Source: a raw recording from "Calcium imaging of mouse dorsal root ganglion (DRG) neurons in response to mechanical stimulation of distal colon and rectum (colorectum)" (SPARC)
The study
The authors image whole ganglia ex vivo, still connected to the distal colon and rectum, to characterize how sensory neurons respond to mechanical stimulation (distension, mucosal shear) and to chemical stimuli, and where responding neurons lie across spinal levels.

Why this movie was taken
It is one of many recordings, not chosen for what it shows and possibly uneventful. It shows the L1 DRG of a male mouse (20.7 weeks, zymosan group). The stimulus, read from the file name, is fluid flow along the colorectal lining (mucosal shear); onset times are not recorded. VGLUT2 sensory neurons express GCaMP6f (brighter when calcium rises); widefield. Only a small share of the neurons serve the colon. Top: fluorescence as deposited, reduced in size. Bottom: same field, aligned, each spot's rise over baseline relative to its surroundings (black none, white 6%), lightly smoothed in space and time; field-wide changes are hidden, and movement, focus shifts or debris can light it up; rings or crescents are probably dust. 175 frames, one kept in 12, about 35 s (timing estimated from this mouse's other recordings); brief events can be missed. Scale not recorded.

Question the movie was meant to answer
Do any neurons in this ganglion change their calcium signal during mucosal shear, and if so where and when?

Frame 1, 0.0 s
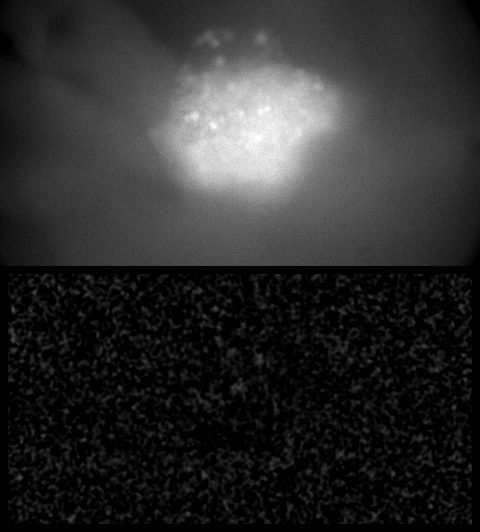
The L1 ganglion houses the cell bodies of sensory neurons, each with one axon that splits into a branch toward the periphery and a branch toward the spinal cord. A minority reach the distal colon and rectum, at this level mainly through the lumbar splanchnic nerves. Flow along the lining should deform mucosal endings and open mechanically gated channels. If spikes follow, they travel up the axon and can invade the soma, where voltage-gated calcium channels open and GCaMP6f brightens. The ganglion is thus a readout of events in the gut, and responders should be few and scattered. Zymosan is used elsewhere to inflame or sensitize the colon, so thresholds here may be lowered, though one recording cannot show that.

The neurons appear to be near baseline now. The packed VGLUT2 cell bodies merge into one glowing mass, with a few brighter somata within it and a loose group of round cells along one margin. That steady brightness probably reflects reporter level, resting calcium and depth, so it does not identify active cells. The map of rise over baseline holds only weak speckle inside and outside the ganglion, with a few faint smudges over it and no distinct soma-sized signal. Whether flow has begun is unknown.

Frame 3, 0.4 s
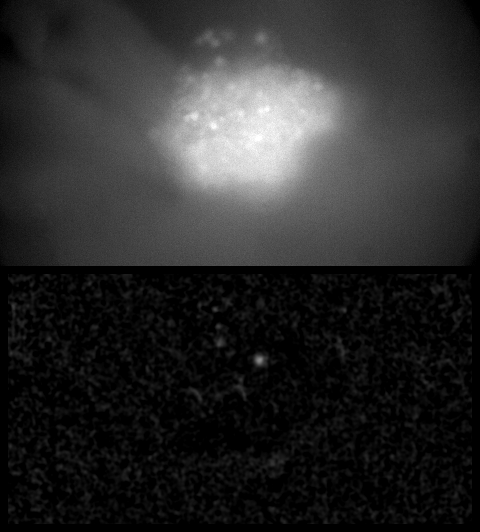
One neuron within the packed part of the ganglion, on the side facing the loose cells, has probably raised its calcium. A compact, soma-sized signal emerges where there was only a faint smudge at the start, is clear within about 0.2 s and slightly stronger now, at a few percent over baseline. A burst of spikes invading the soma and opening voltage-gated calcium channels would produce a rise this fast and this confined to one cell, and GCaMP6f can follow it. The cell does not stand out in the raw fluorescence, so resting brightness did not predict activity.

Several of the loose marginal cells also lighten faintly and together. Weak shared activity is possible, but a slight focus or position shift would do the same to bright cells on a dark surround, and the thin arcs within the ganglion suggest movement or dust. Most neurons remain quiet. Without a flow time, the active cell could be shear-driven or spontaneously firing.

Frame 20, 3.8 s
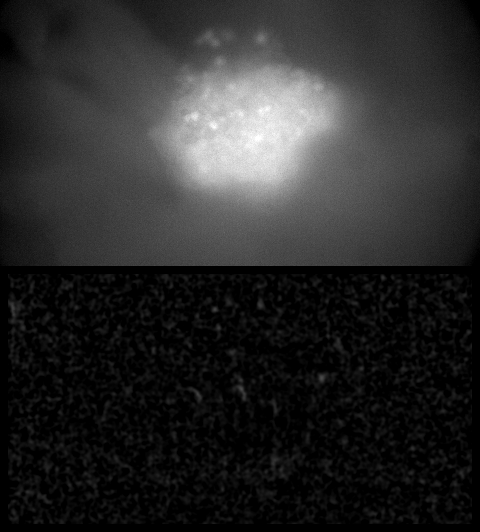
The active neuron has stopped firing, or nearly so, and is clearing its calcium. Its signal holds to about 1.0 s, is clearly weaker by 1.6 s, and is almost lost in the speckle by 2.6 s. That fast rise and slower fall without movement of the spot strengthens the case for a real transient. Calcium pumps in the plasma membrane and endoplasmic reticulum, probably with mitochondrial uptake, would lower soma calcium after a short burst. Continued firing would have held the signal up, so any response to flow was brief.

A second, weaker soma-sized signal at the ganglion edge next to the loose cells persists to about 2.0 s and fades at about the same time. It may be another neuron sharing the same input. The loose cells only flicker faintly, like the persistent arcs, which favours slight movement over activity there. A new faint spot toward the opposite end of the ganglion is too weak and recent to call a response.

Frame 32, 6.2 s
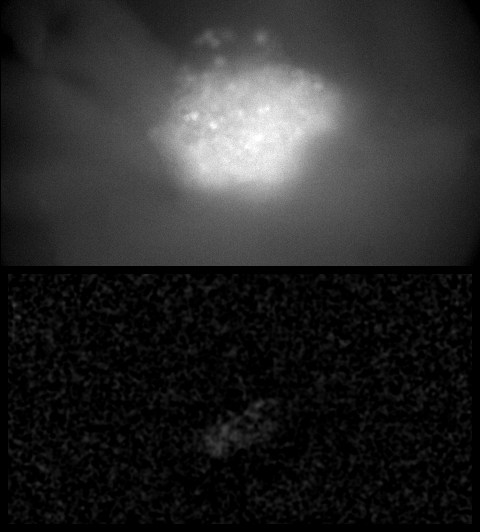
No neuron shows a strong new response here, and the first active cell stays near baseline, so its burst has not been followed by sustained firing. The faint spot toward the far end of the ganglion may be a small transient in another neuron. It is soma-sized and stays in place, holds to about 4.2 s, weakens by 4.6 s and is nearly gone by 5.0 s, a fast rise and slower fall like the first cell's. The flickers among the loose cells fade on the same schedule and the arcs also weaken, so a small shift of the tissue remains an alternative.

At 6.2 s a patchy band, many somata wide, appears within 0.4 s across the packed region away from the loose cells. Afferents from one organ are usually scattered, and shear should not recruit a solid block of neighbours. The band has no soma outlines, so tissue bulging, a focus change or something drifting over the ganglion is likelier, and a weaker smear with a darkened patch at 4.6 s fits that. Synchronous firing of deeper, blurred neurons remains possible; a real transient should stay in place and decay over a second or so.

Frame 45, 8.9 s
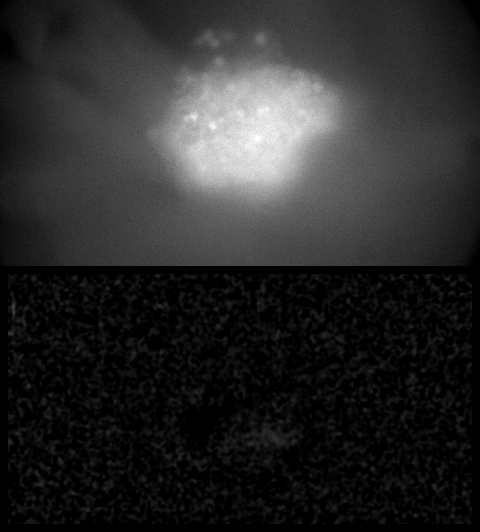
The ganglion shows no convincing new neuronal response, and the broad band now looks like displacement or a focus shift rather than calcium. It keeps much the same outline and strength from 6.2 to 8.4 s, then vanishes within about 0.4 s. Staying in place was one mark of a real transient, and sustained firing could explain the plateau. But many somata would then have to stop together and clear calcium far faster than the first active cell, which took more than a second.

Part of the same tissue also drops below its surroundings by 8.9 s, while a weaker smear appears beside it. Calcium clearance should return neurons to baseline, not swap a bright patch for a paired dark and bright one. A faint streak just outside the packed cells at 8.0 to 8.4 s fits the same cause. Gut contraction or flow might be tugging the attached nerve, but that is a guess. The first active neuron stays quiet.

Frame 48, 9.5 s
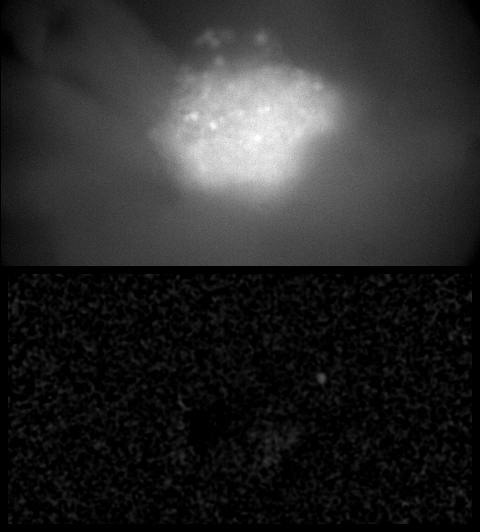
A single neuron near the edge of the packed ganglion, to one side of the broad smear, has probably begun to raise its calcium. A soma-sized signal is barely above the speckle at 9.3 s and distinct by 9.5 s, at about 2% over baseline. This resembles the first transient in speed and confinement, so a short burst of spikes opening voltage-gated calcium channels in the soma is the likeliest cause. It is a different neuron from the first active cell, which lies many cell widths away and stays quiet. It does occupy the place of the faint spot seen near 3.8 s, so this may be its second and stronger burst, and that earlier spot is now more likely to have been calcium. Staying in place and fading over a second or so would support this.

The paired dark and bright patches strengthen together at 9.1 to 9.3 s, then both weaken by 9.5 s, which supports shifting tissue rather than firing by a block of neurons. The compact signal grows as they subside, so the same shift explains it less well, though a small focus change could still contribute. Its link to shear remains unknown.

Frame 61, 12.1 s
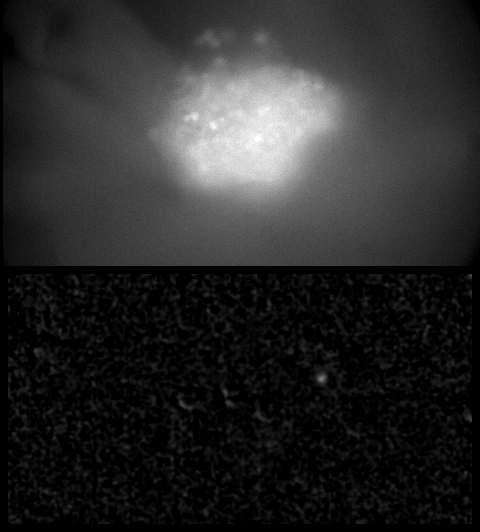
The neuron near the ganglion edge is holding its calcium raised, most likely by continued or repeated firing rather than one short burst. Its signal strengthens slightly until about 10.9 to 11.3 s and is still clear at 12.1 s, in the same place. The first active cell cleared its calcium within a couple of seconds of its rise, so entry through voltage-gated channels here is probably still balancing extrusion, although slower clearance in this cell is possible. The fade expected earlier has not come, but the fixed, soma-sized signal still favours calcium. A slowly adapting afferent under steady flow would behave this way, as would an ongoing spontaneous discharge.

The paired dark and bright patches strengthen at 10.3 and 11.3 s, weaken between, and have almost gone by 12.1 s, when arcs beside the brightest somata mark a small shift. The neuron's signal follows neither. Nothing here shows whether perfusion, gut movement or something else shifts the tissue. No other neuron clearly responds.

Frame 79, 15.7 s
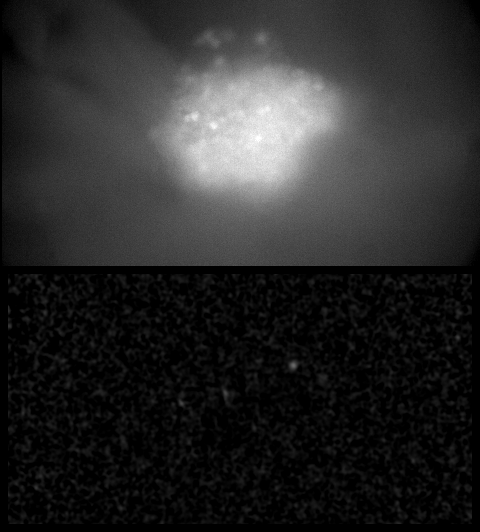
A second neuron a few cell widths from the edge cell, on its inner side, has now fired in turn. Its calcium is not visibly raised at 13.3 s, is clear at 13.9 s, strongest at 14.5 to 15.1 s and already falling at 15.7 s. That profile suits a burst of spikes lasting about a second, followed by pumping and buffering of the calcium. Both somata are raised together at 13.9 s, so these are two cells rather than one displaced spot.

The neuron active at the start is a third cell, on the far side of the second one, and it also seems to stir: a weak rise of about 1% appears at its position from about 14.1 s, peaks near 14.7 s and is faint by 15.5 s. A few spikes would be enough for that.

Meanwhile the edge neuron slows or stops firing: its signal declines from about 12.7 s and is only a faint trace by 15.7 s. The handover could reflect flow reaching separate receptive fields, or unrelated spontaneous firing. Coupling through satellite glia, which increases in mouse ganglia after colitis (PMC4602093), is a weaker guess. The arcs beside the brightest somata persist without following these cells, so tissue shift explains the transients poorly.

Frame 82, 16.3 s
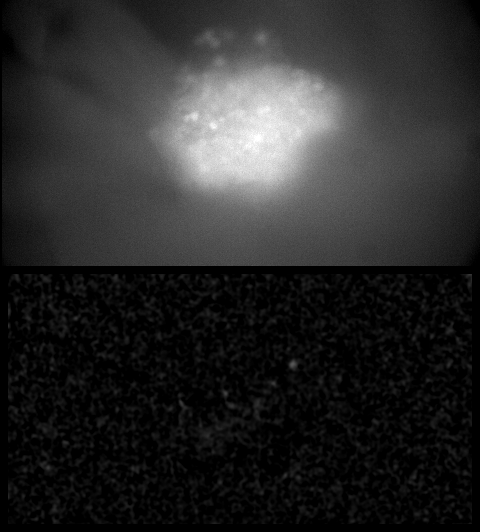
The second neuron is still clearing calcium from its burst. Its signal stays in place and dims only slightly from 15.7 to 16.3 s, so it has now outlasted its peak by about a second. Gradual removal by pumps and release from buffers would give this tail, perhaps with a few late spikes slowing it. The edge neuron's faint trace is lost in the speckle by 16.3 s, so its firing has probably stopped.

Meanwhile the ganglion seems to shift again. A weak, outline-free smear returns across the packed somata from 16.1 s, the arcs beside the brightest cells change shape, and one bright soma in the raw fluorescence looks less sharp. A slight focus change explains these together better than a block of neurons firing. A faint speck between the second neuron and the smear at 16.3 s is too weak and recent to count as a third responder.

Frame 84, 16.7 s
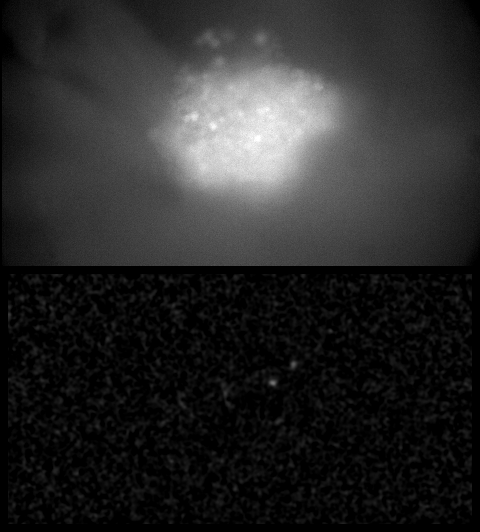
Another neuron, on the side of the second one facing the packed centre of the ganglion, has now probably fired. The speck I held back from counting at 16.3 s strengthens in the same place at 16.5 s and by 16.7 s is a compact, soma-sized signal slightly brighter than the second neuron. A short burst of spikes letting calcium into the soma would produce this rise of about 0.4 s. The broad smear fades by 16.5 s while this signal grows, so the focus shift that probably made the smear does not explain it well. This soma stayed at baseline from the start until about 15.7 s, so it is newly recruited and distinct from the cells active earlier.

The second neuron stays in place and dims a little, as expected if it is still clearing calcium. Two nearby cells are therefore raised at once, but with different onsets, which fits separate spike trains better than one shared, synchronous input. Flow sweeping across neighbouring receptive fields could stagger them, as could unrelated spontaneous firing.

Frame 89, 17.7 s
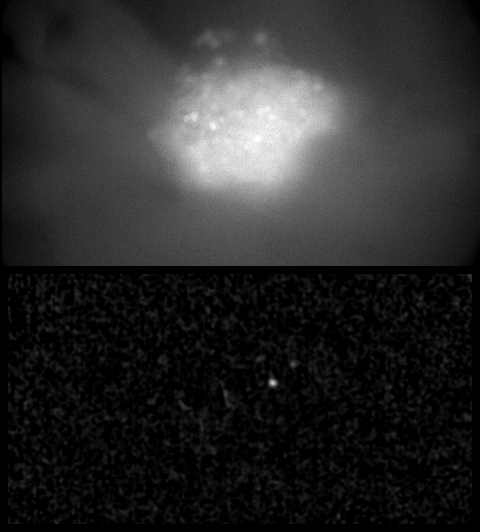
The third neuron is firing again, and harder than before. Its calcium dips from 16.7 to 17.1 s, then climbs from 17.3 s to well above its earlier peak by 17.7 s, making it clearly the strongest signal in the ganglion. A second volley of spikes, adding calcium before the first load was fully cleared, would produce this stepwise rise in one soma. That strengthens the case that this is a neuron and not a focus artefact.

The second neuron fades almost into the speckle by 17.3 s, then returns weakly by 17.5 to 17.7 s. Because both cells dip and recover at nearly the same time, and arcs persist beside bright somata, a small focus shift may contribute. It could explain the second cell's slight recovery, but not a rise several times larger in its neighbour. A mucosal afferent excited by pulses of flow could fire in such repeated bursts, as could a spontaneously active one. A faint smudge nearby lies over the neuron that was active at the start. A few spikes there are possible, but it is still too weak to separate from the shift.

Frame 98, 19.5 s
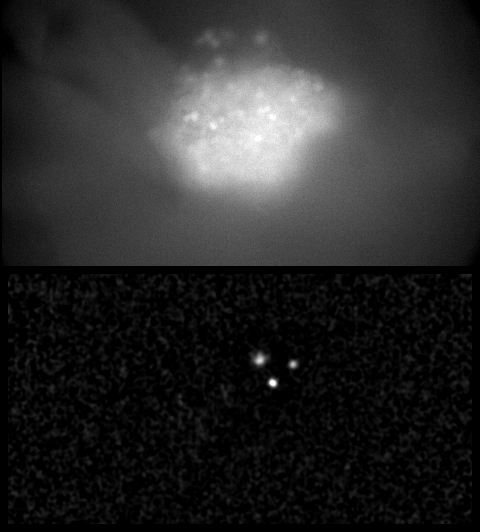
Three neighbouring neurons now have raised calcium together, the strongest activity so far. The third keeps its calcium near or above the display's 6% ceiling from 18.1 to 19.5 s and now stands out in the raw fluorescence, so it is probably still firing rather than clearing one burst. In the raw signal its rise has almost levelled, at about 8% over the surrounding tissue, as expected when calcium entry and extrusion balance. The second is lost in the speckle at 18.1 to 18.3 s, then recovers from 18.5 s and is clear by 18.9 s, which suggests a new volley of spikes.

The neuron active at the start completes the trio. A signal appears at its position at 19.3 s and strengthens steeply by 19.5 s, already well above its first transient, where only weak smudges showed at about 14.7 and 17.7 s. Its broader outline suggests a large soma or a deeper one scattering light. The arcs weaken as these signals grow, so tissue shift explains them poorly.

Staggered onsets followed by overlapping activity would fit mucosal afferents recruited as flow builds. Spontaneous bursting or local coupling remains possible, since flow onset is unknown.

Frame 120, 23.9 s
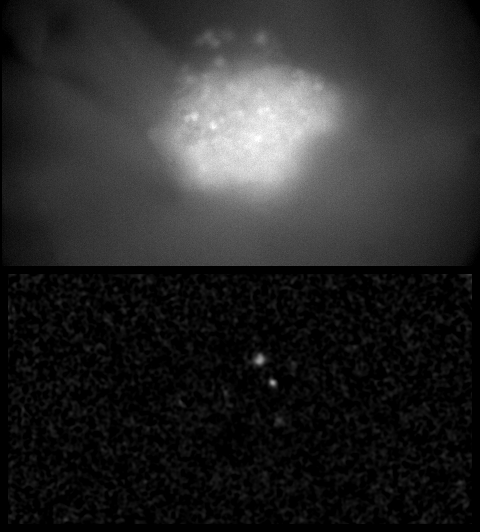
The third neuron and the one active since the start have probably stopped firing or slowed sharply, and their calcium is falling together. The first cell climbs to a peak at about 20.3 to 20.9 s, roughly twice its opening transient in the raw signal, then fades steadily. The third stays near the display ceiling to about 20.9 s, then weakens, and by 23.9 s no longer stands out in the raw fluorescence. Both remain raised after about three seconds of decline. The first cell makes the comparison within one soma: it cleared its opening burst with a time constant near 1 s, but has lost only about half of this larger load in about three seconds. Mitochondria slowly returning calcium they took up could prolong the tail, as could tapering spikes.

The second neuron dropped out first, already weak by 20.3 s and almost lost by 21.7 s, so its latest volley was short. The parallel decline of the other two would fit a shared drive ending, such as weakening flow or adapting endings, but similar clearance after independent bursts would look the same. A faint, diffuse smudge deeper in the packed cells at 23.9 s is too new to call.

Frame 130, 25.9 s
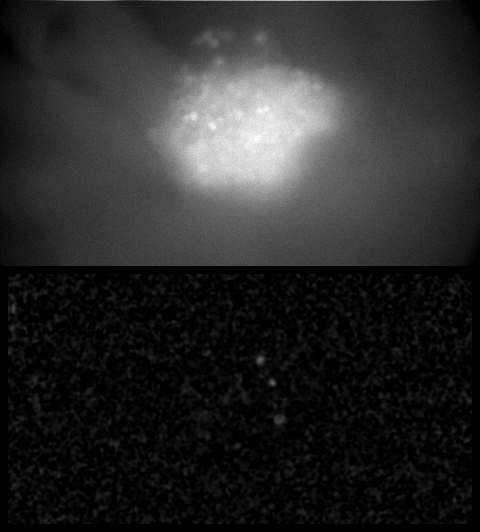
The first and third neurons are still clearing calcium. Both weaken further without moving and are only modestly above the speckle by 25.9 s, about five seconds after their decline began. So long a tail suggests slow release from mitochondria and buffers, or a few late spikes slowing the fall. The small flickers along the way are too slight to count as new bursts, and the second neuron stays quiet.

A fifth neuron, deeper in the packed cells, is probably now active. The smudge I held back at 23.9 s stays in place from about 24.1 s, persists weakly and is soma-sized by 25.9 s, almost as strong as the fading pair, with a matching rise of about 2.5% over its surroundings in the raw fluorescence. A slow, low rise fits sparse firing or a deep, blurred soma better than a sharp burst. Its outline turns crescent-like at 25.3 to 25.5 s while the tissue shifts slightly, so movement colours it, but its fixed position favours calcium. If so, its rise as the others fall argues against one shared drive simply ending.

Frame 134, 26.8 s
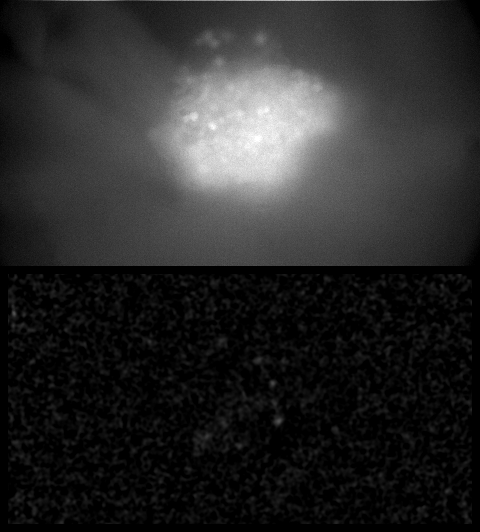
The first and third neurons are nearly back to baseline. The first, nearer the loose cells, fades almost into the speckle by 26.8 s, while the third keeps a weak but compact signal. They are no longer falling together, which fits separate clearance rates, or a few late spikes in one cell, better than a single shared time course. Part of the last drop may be focus, because the tissue seems to shift again.

The fifth neuron still holds its calcium raised, now as the strongest signal in the ganglion. It tightens and brightens slightly to about 26.4 to 26.6 s, then levels off, as expected if sparse firing keeps calcium entry close to extrusion. Its persistence for nearly three seconds supports a real response, although its changing outline and the darkened tissue beside it mean movement contributes.

A faint, outline-free smear returns across the packed somata by 26.8 s, and displacement explains that better than a block of neurons firing. A cell at the ganglion rim lightens from about 26.4 s. It sits where the weaker soma-sized signal faded by about 3 s, so this may be the same neuron starting to fire again, though the shift leaves that open.

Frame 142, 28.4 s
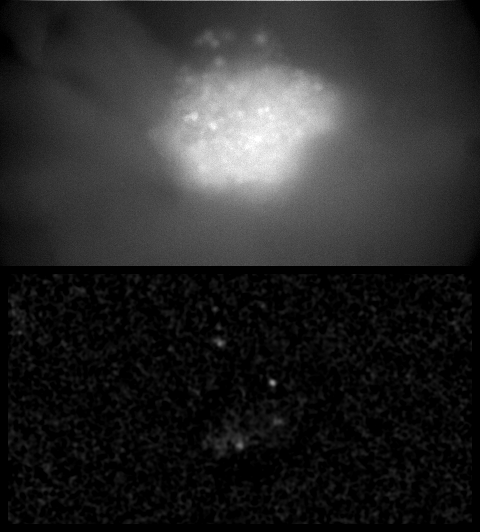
The third neuron, which had kept a compact signal at 26.8 s, has probably fired again. Its calcium sinks almost into the speckle by 27.4 to 27.6 s, then climbs from 27.8 s to become the strongest compact signal in the ganglion by 28.2 to 28.4 s. A new volley of spikes would explain so quick and local a rise, although bright somata in the raw fluorescence also look sharper now, so focus may contribute.

The fifth neuron fades by 27.6 to 27.8 s and returns only as a blur as the smear reappears. In the raw fluorescence it slips only a little, so slow clearance or sparse firing is still likely, with tissue shift altering its outline.

The rim neuron keeps brightening even while the smear is fading, and has been climbing for about two seconds. That steady rise favours calcium entry, but faint specks on neighbouring loose cells mean displacement may add to it. Deeper in the packed tissue, a speck persists through that fading and strengthens by 28.4 s. It may be another active neuron, but the returning smear now surrounds it.

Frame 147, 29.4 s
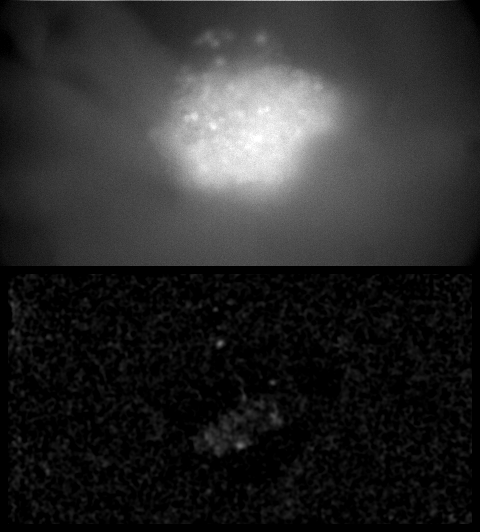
The neuron that refired is clearing its calcium after only a brief burst. Its signal falls steadily from 28.4 s and is a weak spot by 29.4 s, with no plateau to suggest continued firing.

The rim neuron now looks more like a true responder. Its signal stays in place, changes from a blurred patch to a compact soma by 29.0 s, and remains bright to 29.4 s while the faint signals on nearby loose cells stay weak. Low-rate firing that keeps calcium entering would explain about three seconds of rise and plateau, though better focus may account for some of the sharpening. Having probably fired in the opening seconds too, it seems to be intermittently active.

The speck on the opposite side holds its strength as the surrounding smear thins at 28.8 to 29.0 s and regrows by 29.4 s, so another active neuron is plausible there. The smear itself, growing with thin arcs and darkened tissue beside it, still suggests displacement. At its end, the fifth neuron's signal becomes a streak with two peaks about one soma apart. A neighbouring neuron is probably starting to fire beside the fifth, although the smear still blurs both.

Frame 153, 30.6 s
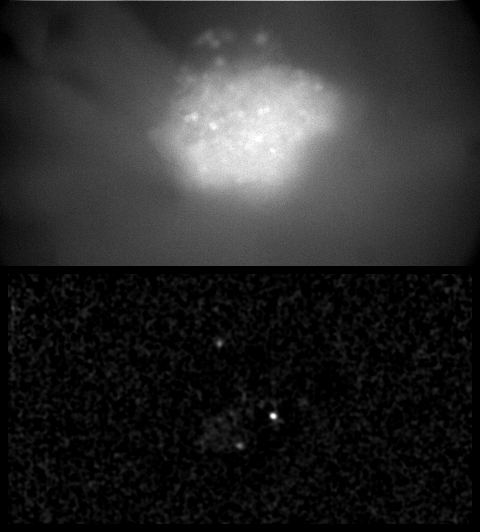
A neuron deep in the packed cells, at the end of the smear, is now firing hard. Its signal becomes compact by 29.8 s, stays modest to 30.2 s, then climbs steeply to the display ceiling by 30.6 s, when the soma also stands out in the raw fluorescence. A few early spikes followed by a denser volley, loading calcium faster than pumps remove it, would give this stepped rise. The smear thins as the cell brightens, so displacement explains it poorly. It is the immediate neighbour of the fifth neuron, about one soma away: both peaks showed side by side at 29.0 to 29.4 s, and the fifth cell's then fades while this one grows. Other active cells have not moved, so a sliding tissue does not explain the step from one position to the next.

The speck on the smear's border keeps its place and most of its strength as the smear fades, so it is now a more likely responder. The rim neuron stays raised but dims slightly, probably as firing slows. The refired cell has almost cleared to baseline. This staggered activity still suggests separate spike trains, with no proven link to shear.

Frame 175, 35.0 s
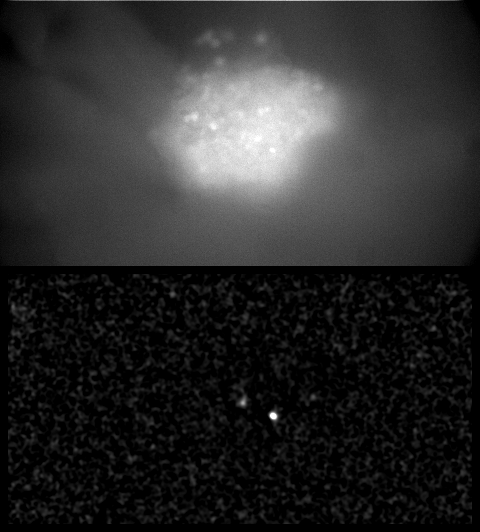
The deep neuron is still firing hard as the recording ends. Its calcium stays at or near the display ceiling for more than four seconds. Within that time it eases slightly at about 31.4 s, climbs again to about 33 s and then holds, at about 11% over the surrounding tissue in the raw fluorescence. Clearance alone should have shown a decline by now, so ongoing spikes probably keep calcium entering, and the second climb suggests that firing sped up. In mouse ganglia imaged in a similar way, GCaMP6f could no longer separate single spikes reliably at 8 per second (PMC6513768), so a smooth plateau is compatible with steady firing. A slowly adapting afferent under steady flow would do this, as would sustained spontaneous discharge.

Two other neurons have stopped or slowed sharply. The rim neuron is nearly at baseline by about 32.2 s. The cell on the smear's border fades gradually from 31.4 s and is almost lost by 34.2 s, while the smear thins and returns, which supports calcium there rather than displacement.

By 35.0 s an arc near the deep neuron has become a compact spot, possibly another soma starting to fire, but the arc's history and a noisier last frame leave this open. Several scattered neurons clearly changed their calcium at staggered times. Without a flow onset, none can be tied to shear.

